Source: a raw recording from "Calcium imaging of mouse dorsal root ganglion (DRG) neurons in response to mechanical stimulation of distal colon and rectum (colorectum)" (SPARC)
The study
The authors keep mouse dorsal root ganglia (DRG) connected to the distal colon and rectum ex vivo, in warm Krebs solution, and image sensory neurons while the colorectum is stimulated mechanically (distension, mucosal shear) and then chemically. The aim is to characterise the chemosensitivity of colorectal afferents and locate them among thoracolumbar and lumbosacral ganglia.

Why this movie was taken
It is one of many recordings, across ganglia, mice and stimuli, of responses to colon stimulation. It shows the T13 ganglion of a male mouse, 22.8 weeks, zymosan group (treatment not explained in the record). The stimulus, inferred from the file name, is probably graded distension (15 to 60 mmHg); onset times are not recorded. "Lyr2" may mean a focal layer; this is unsure. VGLUT2 sensory neurons express GCaMP6f (brighter when calcium rises). Only a small share of a ganglion's neurons serve the colon. Widefield. Top: fluorescence as deposited, reduced. Bottom: same field, aligned, each spot's rise over baseline relative to its surroundings (white 4%), lightly smoothed; field-wide changes are hidden, and movement, focus shifts or debris can light up. 175 frames, one in 12 kept, about 35 s (timing estimated from other recordings); brief events may be missed. Scale unknown.

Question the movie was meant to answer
Do any neurons in this ganglion change calcium during the probable colorectal distension, and if so which, when and for how long?

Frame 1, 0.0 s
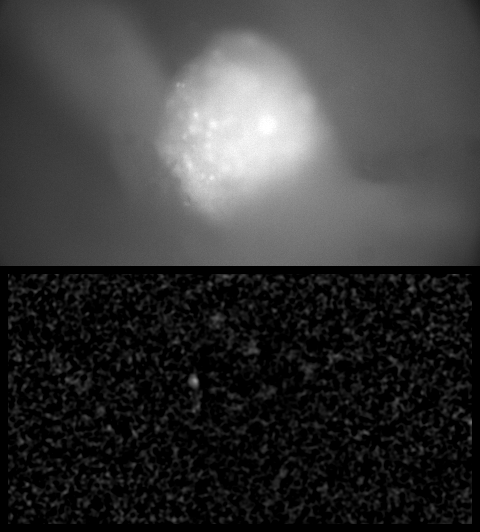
This is a T13 dorsal root ganglion, a cluster of sensory cell bodies whose peripheral axons run to body wall and viscera and whose central axons enter the spinal cord. From other work, only a small minority of thoracolumbar neurons reach the colon, through the splanchnic nerves. Stretch of the gut wall opens mechanically gated channels in their endings, and the resulting spikes can invade the soma, where voltage-gated channels admit calcium and GCaMP6f brightens. The recording asks which VGLUT2 neurons do this during what is probably graded distension; zymosan, often used to sensitise colon afferents, may have altered their excitability.

At the start the ganglion is largely quiet. Individual somata are resolved along one flank, while the rest merges into out-of-focus glow, so activity in deeper neurons could go unseen. Resting brightness reflects indicator level as well as calcium, so the brightest cells need not be active. One compact, soma-sized spot in the resolved flank already stands above its own baseline, with a weaker patch beside it. This is probably a neuron with raised calcium, either firing spontaneously or caught after an earlier event; a small tissue or focus shift remains possible. With onset unknown, it cannot yet be tied to the colon.

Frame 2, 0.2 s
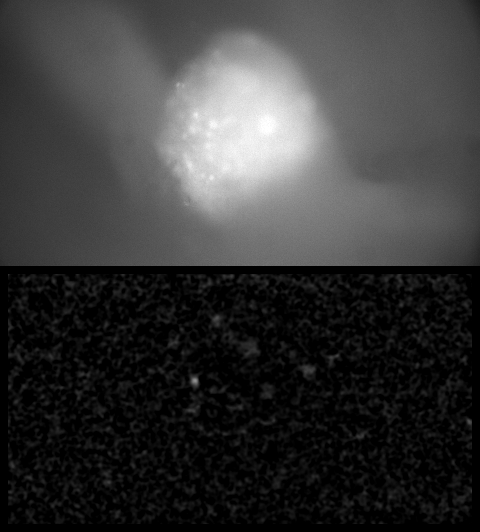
The same neuron in the resolved flank still holds its signal above baseline, so this is not single-frame noise. It shows no clear further rise, and its spot is only slightly more compact. Somatic calcium in sensory neurons typically takes from hundreds of milliseconds to seconds to clear, so 0.2 s of persistence fits either continued firing or the tail of an earlier burst. The cell bodies around it have moved by only a small fraction of a soma's width since the first frame, so displacement is unlikely to produce this signal; raised calcium is the better reading. The weaker patch beside it has changed shape rather than strengthened and does not fill a soma, so it gives no support for a second active neuron.

A few faint, broad patches over the blurred part of the ganglion, already hinted at before, stand out a little better. They could be deeper neurons with modestly raised calcium, their light scattered by overlying tissue, but they are too close to the background to call responses. No new neuron has clearly been recruited, so nothing yet points to a distension response.

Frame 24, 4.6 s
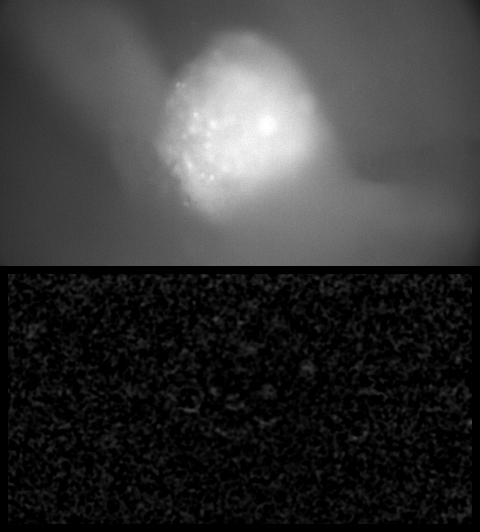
The neuron that stood out empties its calcium in stages and then returns to rest. Its signal holds until about 1.2 s, falls to less than half by 1.8 s, climbs again to a second peak near 2.6 s, and is close to background by 3.2 s. A passive decay should not climb again, so the second peak is probably a new spike or short burst, after which pumps in the plasma membrane and endoplasmic reticulum probably clear the calcium as GCaMP6f releases it. The ganglion keeps almost exactly the same position throughout, so tissue movement does not explain either the fall or the second rise. The neuron was already active when the recording began, with no tissue shift to mark a stimulus, so this is probably ongoing firing.

The weak patch beside it has become a thin crescent, with similar arcs elsewhere in the field. Calcium should fill a soma, so these are not active cells; they are probably marks on the optics, offset slightly from the aligned tissue. The broad deeper patches waver without a lasting rise and are mostly fainter now. No new neuron is clearly recruited.

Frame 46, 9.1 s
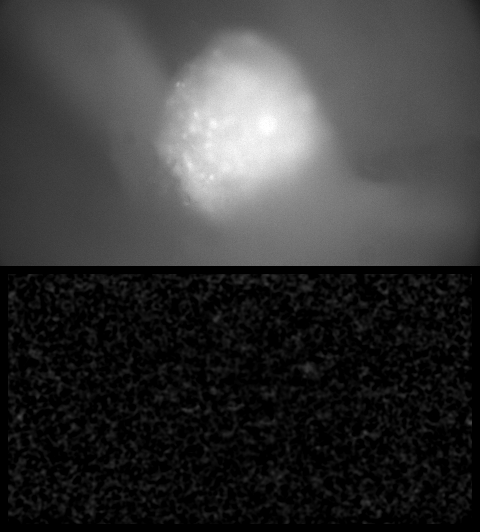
The neuron active at the start fires again briefly: its soma brightens at 6.2 s, peaks at about half its opening strength near 6.4 to 6.6 s and has faded by 7.0 s. A rise and fall this quick would fit one or a few spikes; in lumbosacral ganglia GCaMP6f follows single spikes (PMC6513768). No other soma shows a clear rise.

The ganglion itself begins a small shift toward its outer rim at about 5.8 s, less than a tenth of a soma's width, and holds it, while the flank's arc fades slightly. A repeat distension recording of this ganglion starts to shift at the same moment, so this may be the first pressure step, although a mucosal-shear recording shows a similarly small shift at about 5.4 s. The brief transient follows within a second and could be an evoked response, but the cell was also firing before any shift.

One weak, broad patch at the ganglion margin opposite the resolved flank persists throughout, so not all the patches merely wavered. It coincides with a blurred round body and neither climbs nor decays like a spike-driven transient. The large, bright round body in the blurred region also shows no lasting rise, so its brightness probably reflects indicator level, resting calcium or autofluorescence.

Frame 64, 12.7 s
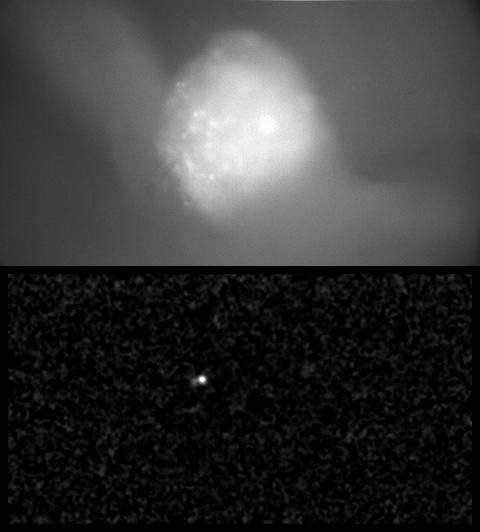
A second neuron in the resolved flank has switched on, the first sustained calcium rise whose onset this movie catches. Its soma begins to brighten at about 10.1 s, is clearly raised by 10.9 s, peaks near 12 s at about 6% above rest and is only slightly lower at 12.7 s. A climb spread over nearly two seconds fits repeated spikes, each opening voltage-gated calcium channels and adding calcium faster than it is removed. The flank moves by only a small fraction of a soma's width meanwhile, so movement is not the cause.

This is not the cell that was active at the start. That neighbour, about one soma's width away, is the weak patch beside it: it brightens separately near 11.3 s and again near 12.5 to 12.7 s while the new neuron stays high. Two adjacent neurons are therefore active together, with different time courses.

The small tissue shift that began near 5.8 s relaxes at about 10.6 s, after nearly 5 s, as it does in a repeat distension recording; this lab has used 5 s pressure steps (PMC6513768). If that was the first step, the neuron started near its end and climbed after release. A new small shift begins near 12.2 s. No other neuron clearly joins.

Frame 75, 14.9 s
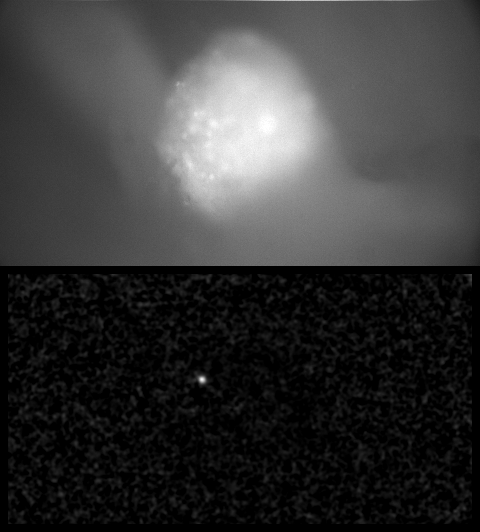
The neuron keeps its calcium raised, now for nearly 5 s since onset, but not at a steady level. Its soma dims from 12.7 s to a low near 13.9 s, still well above rest, then brightens again through 14.5 s and stays high at 14.9 s. Partial clearance followed by a new rise would fit firing that slackened and then resumed, so that fresh calcium entry overtook removal. A single burst with passive decay should not climb again. The arc elsewhere in the flank is clearest around the dip, but the tissue moves by only a small fraction of a soma's width across it, too little to explain a fall of about a third.

Its neighbour, the cell active at the start, falls back by about 13.1 s and does not return when the soma recovers, so the two neurons are not simply sharing one calcium signal or one source of scattered light. No further neuron is recruited.

The ganglion is still held slightly toward its outer rim. If this is a second, stronger pressure step, the neuron was already near its peak when it began and is lower during it, so its firing does not follow distension simply. Irregular ongoing activity fits better.

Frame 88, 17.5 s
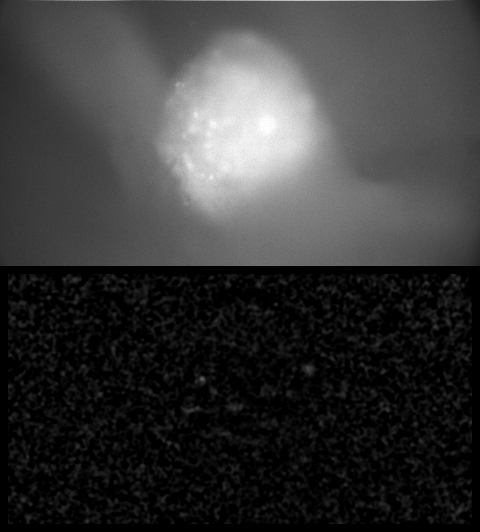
The neuron is losing its raised calcium, about 7.5 s after it switched on, probably because its firing is tapering off and removal now outpaces entry. Its soma dims from 14.9 s, recovers slightly to a third small peak near 16.3 s, then falls to a faint remnant by 17.5 s, not quite at rest. The stepwise decline, with each peak lower than the last, would fit bursts of spikes that weaken or spread apart while calcium is still being cleared. The tissue position changes little between 15.9 and 16.9 s, so the third peak is probably also real.

The small shift toward the outer rim, held since about 12.3 s, releases at about 17.1 s. It lasted nearly 5 s, and the repeat distension recording of this ganglion releases at the same time, so it was probably the second pressure step. The neuron faded through its second half rather than holding up with the load, which argues against a slowly adapting response to that step.

As the tissue relaxes, broad patches appear at the opposite margin and in the blurred region. The margin patch had been weak at 14.9 s, so displacement is likelier than a steadily active deeper neuron, but a late-recruited neuron remains possible.

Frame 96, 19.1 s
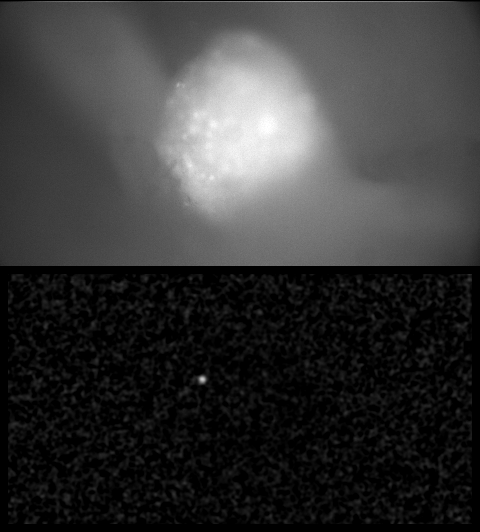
The neuron that switched on near 10 s is firing again, probably in a new burst before the last one had fully cleared. Its calcium sinks to about a fifth of its peak by 18.3 s, then rises visibly at 18.5 s and is high by 18.9 to 19.1 s. A rise this fast fits spikes reopening the soma's calcium channels, and its onset comes about 8 s after the previous one.

The ganglion is pulled toward its outer rim again, in a step of nearly one tenth of a soma's width or more at about 18.7 to 18.9 s, and the flank's arcs vanish as it moves. The soma is already rising at 18.5 s with the arc still clear, and the same rise appears in its brightness relative to adjacent tissue, so renewed firing is likelier than refocusing. The repeat distension recording shifts at this moment too, so this is probably the third pressure step.

The burst therefore begins close to the step's onset, as an evoked response would. But the time between kept frames and the smoothing cannot say which came first, and the earlier burst began near the end of a step, so chance is possible. The opposite-margin patch fades by about 18.5 s, making late recruitment there less likely.

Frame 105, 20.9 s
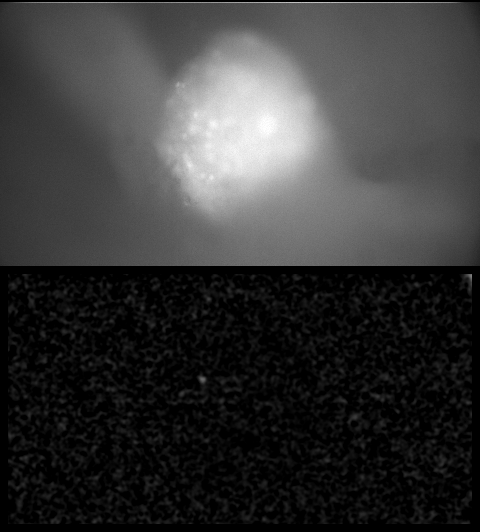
The neuron's second burst is probably ending sooner than its first. Its soma stays high from 19.1 s to about 20.3 s, dims slightly by 20.5 s and is clearly weaker at 20.9 s, though still above rest. The bright phase therefore lasts about 2 s after the onset near 18.5 s, against more than 4 s before. Fewer spikes, and so less calcium to clear, would explain this, with removal now outpacing entry.

Much of the fall comes within the last 0.4 s, and movement may exaggerate it. A faint patch below the soma appears from about 20.3 s, and by 20.9 s faint bands cross the flank and a weak ring appears just outside the opposite margin, where no ganglion soma would be expected. These look more like a shift than new neurons firing.

No second neuron is recruited. Bursts of unequal length suit irregular spontaneous firing, but a colon afferent tracking changing wall tension could do the same.

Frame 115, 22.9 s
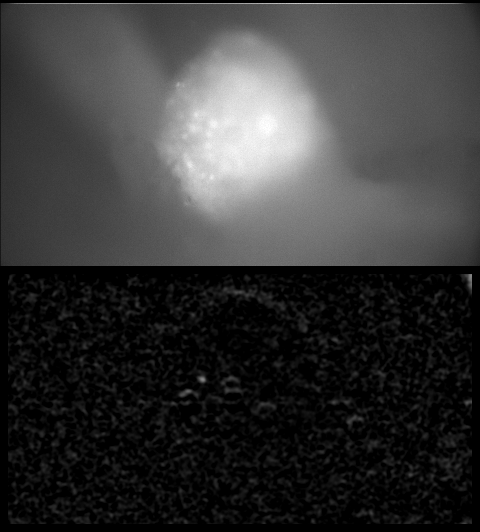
The neuron in the resolved flank starts a third burst, weaker than the first two. Its soma is near background by 21.3 to 21.5 s, faintly raised at 21.9 s, then climbs to clearly bright by 22.9 s, reaching about half its second-burst strength. A climb over about a second, slower than the last onset, would fit spikes arriving at a lower rate and adding calcium gradually.

The ganglion is pulled further toward its outer rim until about 22.3 s, and a band lights along that rim as the edge shifts. From then the tissue stays almost still, yet the soma keeps climbing as a filled spot at exactly its earlier site, and it brightens relative to adjacent tissue by about 1%. Displacement alone does not explain this, although it may alter the apparent size of the rise.

This onset follows the last by about 3.4 s, against about 8 s before, so the firing is irregular. The pull is probably the third pressure step, still held. The neuron has fallen and risen again during it, so it is not simply tracking a constant load; wall contractions against the distending pressure, or ongoing activity unrelated to the colon, could both do this. No second neuron is convincingly recruited.

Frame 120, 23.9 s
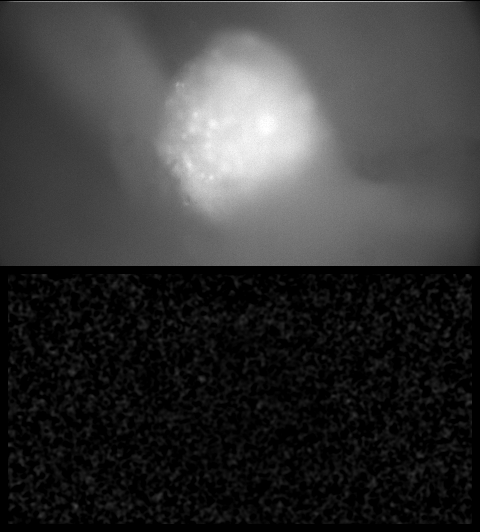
The neuron loses its raised calcium within about a second, ending a short third burst. Its soma is bright until about 23.1 s, is already falling at 23.3 and 23.5 s, and is only a faint remnant by 23.9 s. Few spikes would leave little calcium, so pumps could clear it this fast.

The tissue then moves back: the ganglion holds its shifted position until about 23.5 s and returns over the next half second, while the arcs and the rim band fade. The soma's fall begins before that return, so the decline belongs to the cell, although the movement may sharpen its end.

The pull lasted about 5 s from 18.7 s, and the repeat distension recording of this ganglion is released within about half a second of this moment. It was probably the third pressure step, and the neuron fired twice within it.

No other soma stays raised once the tissue settles, so no wider recruitment was hidden beneath the movement, at least among the resolved cells.

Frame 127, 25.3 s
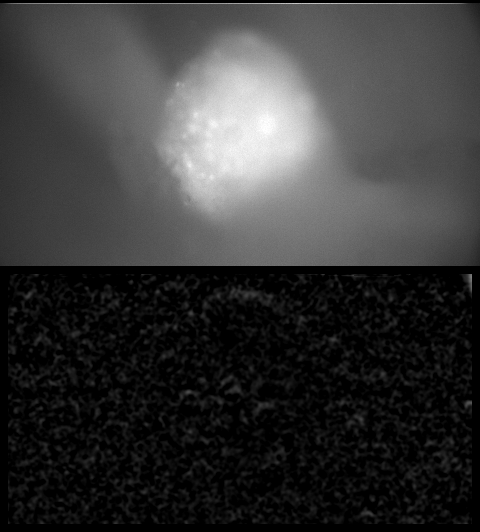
The neuron in the resolved flank returns almost to rest. Its faint remnant at 23.9 s lingers until about 24.6 s, then is lost in the background, and no new rise follows through 25.3 s. Any calcium left from its last activity has therefore probably been cleared, and firing has not detectably resumed. No other resolved soma is recruited.

The ganglion itself then moves. It is still through 25.1 s, but by 25.3 s arcs in the flank and a band along its outer rim have appeared together, within about 0.2 s. Such simultaneous edges fit a pull on the whole tissue rather than many neurons firing at once. The repeat distension recording of this ganglion is pulled at nearly the same time, about 6.6 s after its previous pull as here, so this is probably the start of a fourth and strongest pressure step.

The shift at 25.3 s has the same size and direction as the one near 22.9 s, yet the soma shows only about a third of that brightness. This supports a real, short third burst.

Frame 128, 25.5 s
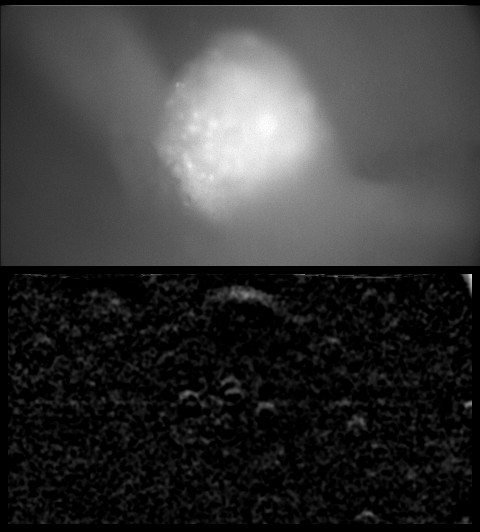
The whole ganglion is still being displaced toward its outer rim, now by most of a soma's width, and no neuron is visibly recruited. The band along that rim and the arcs, faint at 25.3 s, all strengthen together by 25.5 s. Calcium entering a firing neuron should brighten its soma as a filled spot, and separate neurons would have no reason to light on matching sides. Similar arcs lie well outside the ganglion, so they are probably marks in the optics, offset when the image is aligned to the moving tissue; they report movement, not displaced cell bodies.

The recorded field's edge shifts by the same amount, which confirms that the tissue moved and the alignment followed it. A pull transmitted from the distending colon is the likeliest cause, since the repeat distension recording shows the same step and the mucosal-shear recording does not.

The intermittently active neuron shows no filled, soma-sized rise, so its firing has not detectably resumed, although a weak response could be hidden while the tissue is moving.

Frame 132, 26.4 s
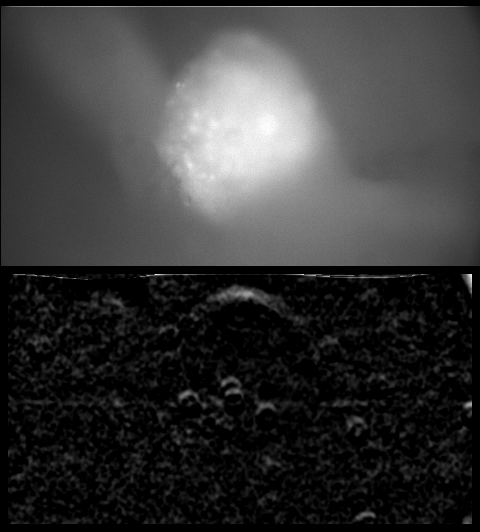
The ganglion stays displaced rather than rebounding, and no neuron is visibly recruited. The band along its outer rim and the arcs persist from 25.5 to 26.4 s, sharpening only slightly. What I called a pull is therefore held for at least a second, as a pressure step would hold it. It is also the largest shift so far, about twice that of the previous step, which fits an ascending series from 15 to 60 mmHg, with each rise in pressure dragging the attached tissue further. The pressure itself is not recorded, so this remains an inference from the movement.

The rim band is probably real tissue, moving or deforming in a way alignment does not fully remove, while the arcs and a faint straight line across the field come from fixed marks in the optics or camera.

The intermittently active neuron shows no filled, soma-sized rise, and its brightness relative to adjacent tissue stays flat, so it has probably stayed quiet. If this is the strongest distension step, it has not detectably driven this cell so far, which is unlike a low-threshold colon afferent, expected to respond at every pressure (PMC6513768).

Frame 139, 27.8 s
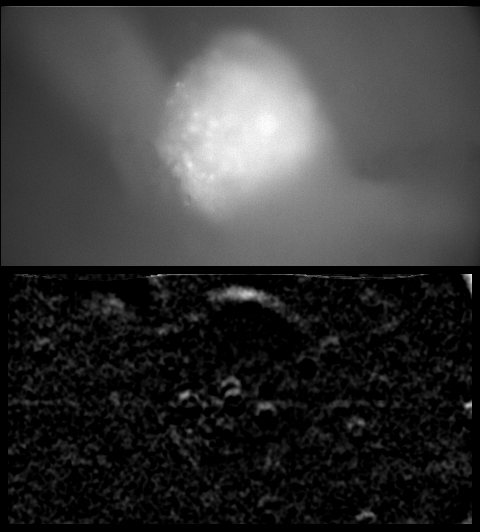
The ganglion remains displaced, now for about 2.5 s, and no neuron is convincingly recruited. The band along its outer rim persists and becomes more compact by 27.8 s, while a diffuse patch beyond the ganglion, over the pale tissue that may be a nerve or root, strengthens slightly. The displacement itself grows a little over this interval, so the tissue is still creeping under load. Creep under steady traction from a colon held at constant pressure would look like this; slow drift is less likely, because the shift began abruptly and coincides with the same step in the repeat distension recording.

In the resolved flank, an arc gradually loses its symmetry and leaves a small brighter spot on one limb from about 27.0 s. A soma beginning to gain calcium there could add to the arc, but the spot neither fills a cell-sized area nor climbs like the earlier bursts, so a changed offset between an optical mark and the tissue is likelier. The intermittently active neuron still shows no detectable response to this held pull.

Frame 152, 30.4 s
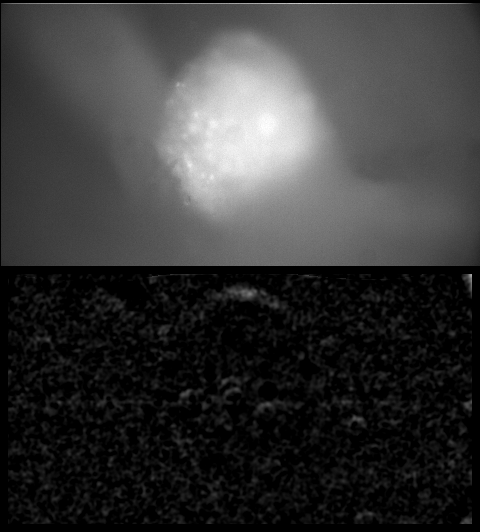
The ganglion holds its displaced position until about 30.2 s, then returns more than halfway by 30.4 s, with no neuron convincingly recruited. The rim band and the patch over the pale tissue beyond it stay nearly constant from 28.2 to 30.0 s, so the earlier creep has ended. They then fade together with the arcs, leaving only a weak remnant.

The pull thus lasts about 5 s, with a quick start and end. That is the length of the pressure steps this lab uses (PMC6513768), and the repeat distension recording of this ganglion releases at about 30.7 s, so this was very probably the last and strongest distension step. The background speckle also dims at 30.4 s, so part of the fading comes from processing.

The small spot on the flank's arc holds steady and fades with everything else, which favours displacement over calcium. No filled soma emerges as the arcs weaken, so the intermittently active neuron shows no detectable firing during the step itself.

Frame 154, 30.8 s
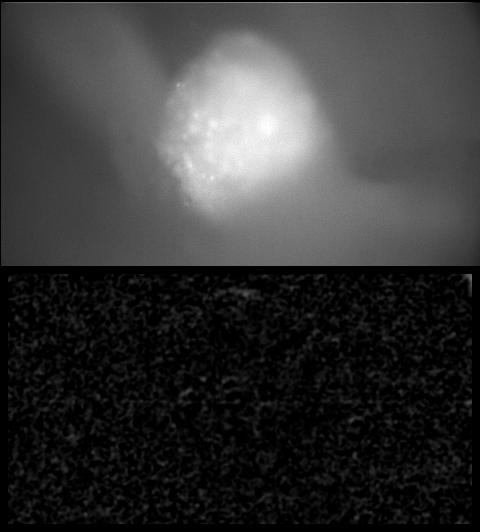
The ganglion recoils most of the way as the pull is released, and the intermittently active neuron may be starting to respond or resume. The rim band and the arcs lose most of their remaining strength by 30.6 s and change little by 30.8 s, while about a fifth of the displacement remains. A quick return with a small remainder fits soft tissue recoiling once traction ends without fully regaining its position.

Somata in the resolved flank also look a little crisper at 30.8 s, so the tissue has probably moved in depth as well, back toward focus. A tiny spot beside the flank's arc at 30.6 and 30.8 s lies at the active neuron's own site. It is faint, about a sixth of the strongest burst, and movement has barely ended, so it is weak evidence for a few spikes at release. Unloading of the colon wall could drive such an off-response, or the cell may simply be resuming its irregular firing. No other resolved soma rises, so the release recruits no wider group here.

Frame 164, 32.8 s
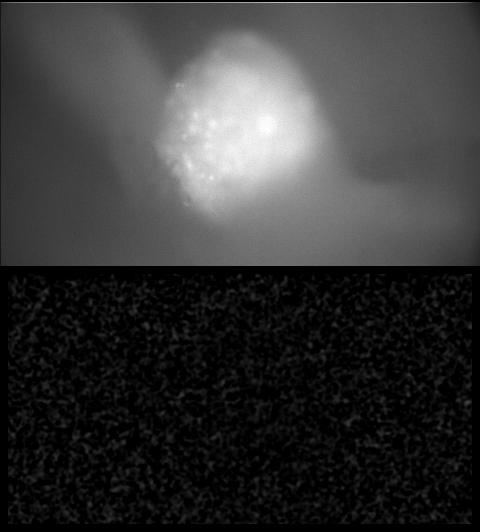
The intermittently active neuron makes a small, brief calcium rise just after the release, then falls quiet. The faint spot at its site peaks near 31.2 s, is still visible at 31.4 s and is almost gone by 32.0 s. It fills an area close to that of the neuron's earlier bursts, sits at the same place and brightens by about 1% relative to adjacent tissue, while the ganglion is nearly still. One or a few spikes would raise a soma's calcium this briefly, so a weak firing event is likelier than a shifted cell edge, although it is small enough for residual movement to have contributed. It comes about 1 s after the pull ended, so it could be an off-response to unloading, or chance.

The ganglion has otherwise settled. The trace along its outer rim is lost by 31.4 s and the arcs weaken unevenly until they are barely above background at 32.8 s, but the tissue does not regain its earlier position; it stays offset by about a fifth of the last pull, as if the preparation had slipped or stayed stretched.

No other resolved soma rises convincingly.

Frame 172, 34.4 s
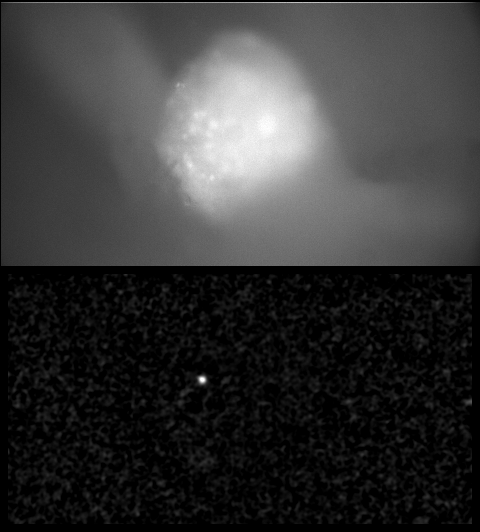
The neuron in the resolved flank is almost certainly firing again, with the cleanest onset in this movie. It is near rest through 33.4 s, faint at 33.6 s, stronger at 33.8 s and bright by 34.2 to 34.4 s, as a filled, soma-sized spot. A climb over about 0.8 s fits successive spikes adding calcium faster than it is removed. Only weak traces of the arcs remain nearby and the ganglion is still, so tissue movement is not the cause.

It is the same intermittently active cell, at the same site as its earlier bursts. Apart from the small rise near 31.2 s it had been quiet for about 10 s, including the whole of the strongest pull. Its return comes about 3 s after release, with no new tissue shift, so no distension step coincides with it. A delayed response to the series is possible, but ongoing bursting is simpler, since this cell fires both within and between the probable steps and not during the strongest one. Its neighbour, active at the start, does not clearly join. A diffuse patch toward the ganglion's lower tip is too faint to count as a further neuron.

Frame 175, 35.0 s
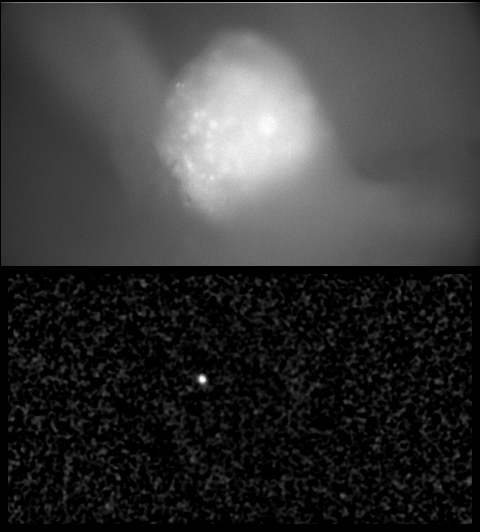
The neuron in the resolved flank keeps its calcium high to the end of the recording, probably because it is still firing. Its soma stays bright and filled from 34.4 to 35.0 s with no sign of decay, about 1.4 s after the rise began. Continued spiking would hold it there, but slow clearance after a short burst could too, and the recording ends before the burst's length can be known.

The diffuse patch toward the ganglion's lower tip spreads into a faint band along that margin by 34.8 s and has almost gone by 35.0 s, so slight movement is likelier than another neuron.

Over the whole movie two adjacent neurons are active. One was firing at the start and gave brief transients near 2.6, 6.4, 11.3 and 12.6 s. The other fired in bursts from about 10.1, 18.4, 21.9 and 33.5 s, with a small rise near 31.2 s. Tissue movement suggests four distension steps, at about 5.8 to 10.6, 12.3 to 17.1, 18.7 to 23.6 and 25.3 to 30.3 s. Neither neuron follows them consistently, and the burster is silent in the strongest. Irregular ongoing firing explains both most simply, although single events, such as the burst near 18.4 s, could have been evoked.

